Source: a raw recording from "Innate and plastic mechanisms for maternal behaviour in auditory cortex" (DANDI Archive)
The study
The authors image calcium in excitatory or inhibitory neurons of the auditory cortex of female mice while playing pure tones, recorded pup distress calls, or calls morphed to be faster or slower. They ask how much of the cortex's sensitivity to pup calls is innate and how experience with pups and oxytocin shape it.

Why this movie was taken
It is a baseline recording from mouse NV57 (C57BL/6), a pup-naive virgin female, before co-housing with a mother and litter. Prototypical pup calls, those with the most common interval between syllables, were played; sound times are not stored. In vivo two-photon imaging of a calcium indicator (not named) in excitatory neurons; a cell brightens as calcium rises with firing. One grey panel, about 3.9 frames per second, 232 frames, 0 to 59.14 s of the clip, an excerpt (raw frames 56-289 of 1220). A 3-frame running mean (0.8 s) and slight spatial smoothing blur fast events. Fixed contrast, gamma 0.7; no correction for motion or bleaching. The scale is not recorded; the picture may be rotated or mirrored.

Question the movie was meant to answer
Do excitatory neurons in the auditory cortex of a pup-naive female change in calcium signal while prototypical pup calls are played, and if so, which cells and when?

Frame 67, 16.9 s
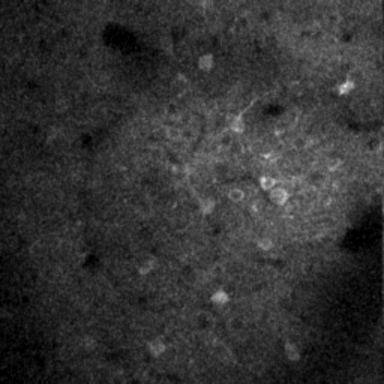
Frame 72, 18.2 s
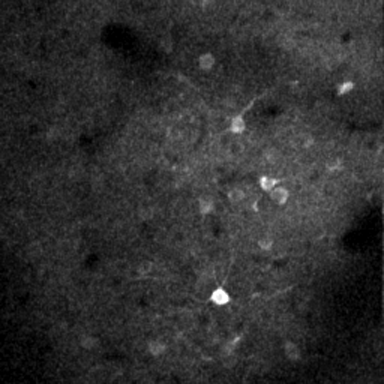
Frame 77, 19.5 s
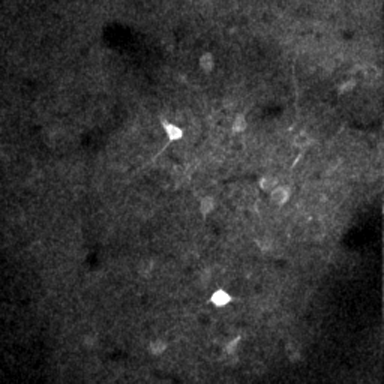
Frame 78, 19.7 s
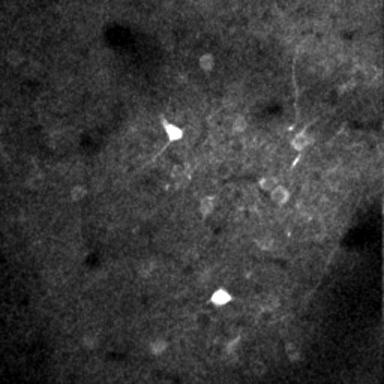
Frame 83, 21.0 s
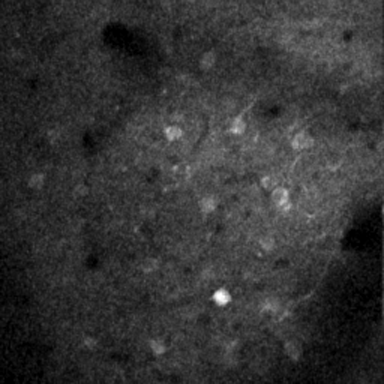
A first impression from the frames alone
Local ensemble fires together about every 10 s, with a different mix of members each time. Seen in frames: the cluster lights at about 16.9, 27.1, 47.6 and 57.9 s and weakly at 38 s, with the nearby mesh rising far more than distant mesh in the clearest bouts, while the round cell stays nearly constant. Inference: regular spacing and repeated membership suggest a timed external input, plausibly pup calls, in a pup-naive female. The oval ring joins strongly in bouts 1, 4 and 5, weakly in 2 and not in 3, so the response varies. Sound times are missing, so an internal rhythm or another timed device is not excluded by this clip alone.

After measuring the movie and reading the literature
Sound-cortex cells fire on a 10-second clock
In a mouse that had never met pups, the same five sound-cortex cells switched on together on four of six beats of an exact 10-second grid, and because the same grid appears in three of five other recordings, they were probably responding to the played pup calls.

Two tests would settle what drives these cells, aligning to the playback log and recording in silence, and neither can be run here. What follows rests on timing alone.

Five excitatory cells in the auditory cortex of one pup-naive female light up together beside a round cell that hardly changes. They do so on 4 of 6 beats of a grid, at frames 67, 107, 187 and 227, mostly rising one- to nearly threefold; at no other time do three or more rise together. The five were picked because they co-fire, but an unbiased count agrees: 22 of 71 automatically placed spots are locked to the grid, where about 4 are expected by chance.

The first reader's 'different mix each time' needs correcting. The four strong bouts resemble one another (r 0.42-0.67), and the oval ring is as strong in the second as in the first. The slots at frames 27 and 147 are nearly empty of these cells.

Half-rise times fit a 40.03-frame period, 10.25 s, with residuals under a tenth of a frame. The record gives raw frame numbers, so clips share an acquisition clock. The phase found here is the strongest phase in 3 of 5 other recordings, two from other mice (p = 0.0009 over all five). In a second recording of the same field, the same cells co-fire twice, both on the grid. An internal rhythm would not keep this phase across animals. The 3-frame averaging blurs onsets but cannot make such a grid; the excerpt limits us to six beats.

Several measurements go the other way. Two of five movies show no lock. Large field-wide bursts also occur off the grid. Motion at this phase is among the highest of all phases in two of the three supporting movies, though not in the main one, so startle or arousal caused by the sound remains possible. That the clocked event is the pup call is inference, though it is the only such event known from the record.

Why are some slots empty? The file names three exemplars. A fixed three-slot rotation fits the five cells in the two NV57 clips (p = 0.013), but neither clip is significant alone, the order is unknown, and the field-wide version fails in the other locked movies. Ordinary trial-to-trial variability, described in PMC12685297, is at least as likely.

The source paper could not be opened, but its abstract reports that naive virgins' cortex is sensitive to prototypical calls, and PMC11538960 already shows cells selective for single mouse syllables. The first reader's interpretation, a timed external input, holds, and it is the ordinary result the recording was designed to capture.

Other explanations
1. Internal slow rhythm, about 2%. Against: residuals below 0.1 frame and the same raw-frame phase in 3 other recordings including two other mice.
2. Acquisition, display or sound-system artefact, about 3%. The 3-frame running mean blurs onsets by about a frame but cannot create a 40-frame grid; the excerpt limits us to 6 slots of about 30; a single focal plane can mix in out-of-plane light. Against: selected cells only, differing by slot, with calcium-like decay. For: dark pixels rise slightly at this phase in the main movie and rec_15981143, as scattered neuropil light would also do; vessel patches rise by up to 0.18 without following the strong bouts.
3. Sound-triggered startle, arousal or movement, or another clocked cue, about 10%. Against in the main movie: step motion ranks 10th of 40 phases, and 4 of the 5 slots from frame 67 on have steps of 0.28 px or less (bout 2: 0.45). For: motion at this phase ranks 1st in rec_15980555 and 2nd in rec_15981143, two of the three supporting movies, so their lock could be partly motion.
4. Slot differences are ordinary variability, state or adaptation, not call identity, about 55%. Two presentations per class per clip cannot decide.
5. Neuropil bleeding into the cells, below 2%. Cell rises mostly 1-2.7 against 0.07-0.26 in near neuropil; lock survives local subtraction.

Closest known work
Nearest opened: PMC11538960 (passages read). Same: two-photon imaging of auditory cortex cells responding to mouse vocalizations, mostly selective for one syllable. Differs: developing mice (P12-P21), adult male calls. Left as new: only that a small neighbouring set in an adult pup-naive female co-responds to playback slots, an example rather than a principle.
PMC5830453 (passages read). Same: neurons in naive mouse auditory cortex activated by pup calls. Differs: Fos tagging and targeted recordings.
PMC12685297 (passages read). Same: repeats of a sound recruit varying subsets of co-tuned cells. Differs: focus on holographic stimulation and tones.
PMC8387235 (passages read). Same: virgins' recordings aligned to played pup calls. Differs: electrophysiology.
PMC13321355 (passages read): brain-wide activity mapping of pup-call responses; cites the source.
PMC7677212 (source, not openable; abstract through record): excitatory cells of naive virgins respond to prototypical calls; the abstract concerns tempo, not exemplars.

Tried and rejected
Blind period scan on detected onsets: 38-40 frames in the main movie, but unrelated values (23.5-42) elsewhere; the fold on raw frame modulo 40 was sharper. Two-slot and four-slot cycles did not fit the five cells. Three-slot cycle field-wide: main p = 0.067, rec_15981118 0.6, rec_15981143 0.73, rec_15980555 0.6. Whole-field pattern correlation favoured lag 3 only weakly (main 0.34 against 0.29 at lag 1). Blind locked spots at p<0.05: main 22 of 71, rec_15981118 10 of 70, rec_15981143 13 of 72, rec_15980555 13 of 74, rec_15980926 5 of 74, rec_15981129 1 of 76. Cells (170,132) and (303,141), the bright event near 19.5-20 s, the big bright cell and (206,61) are not locked. Literature searches for exemplar-specific ensembles in naive virgins found none, but the source could not be read.

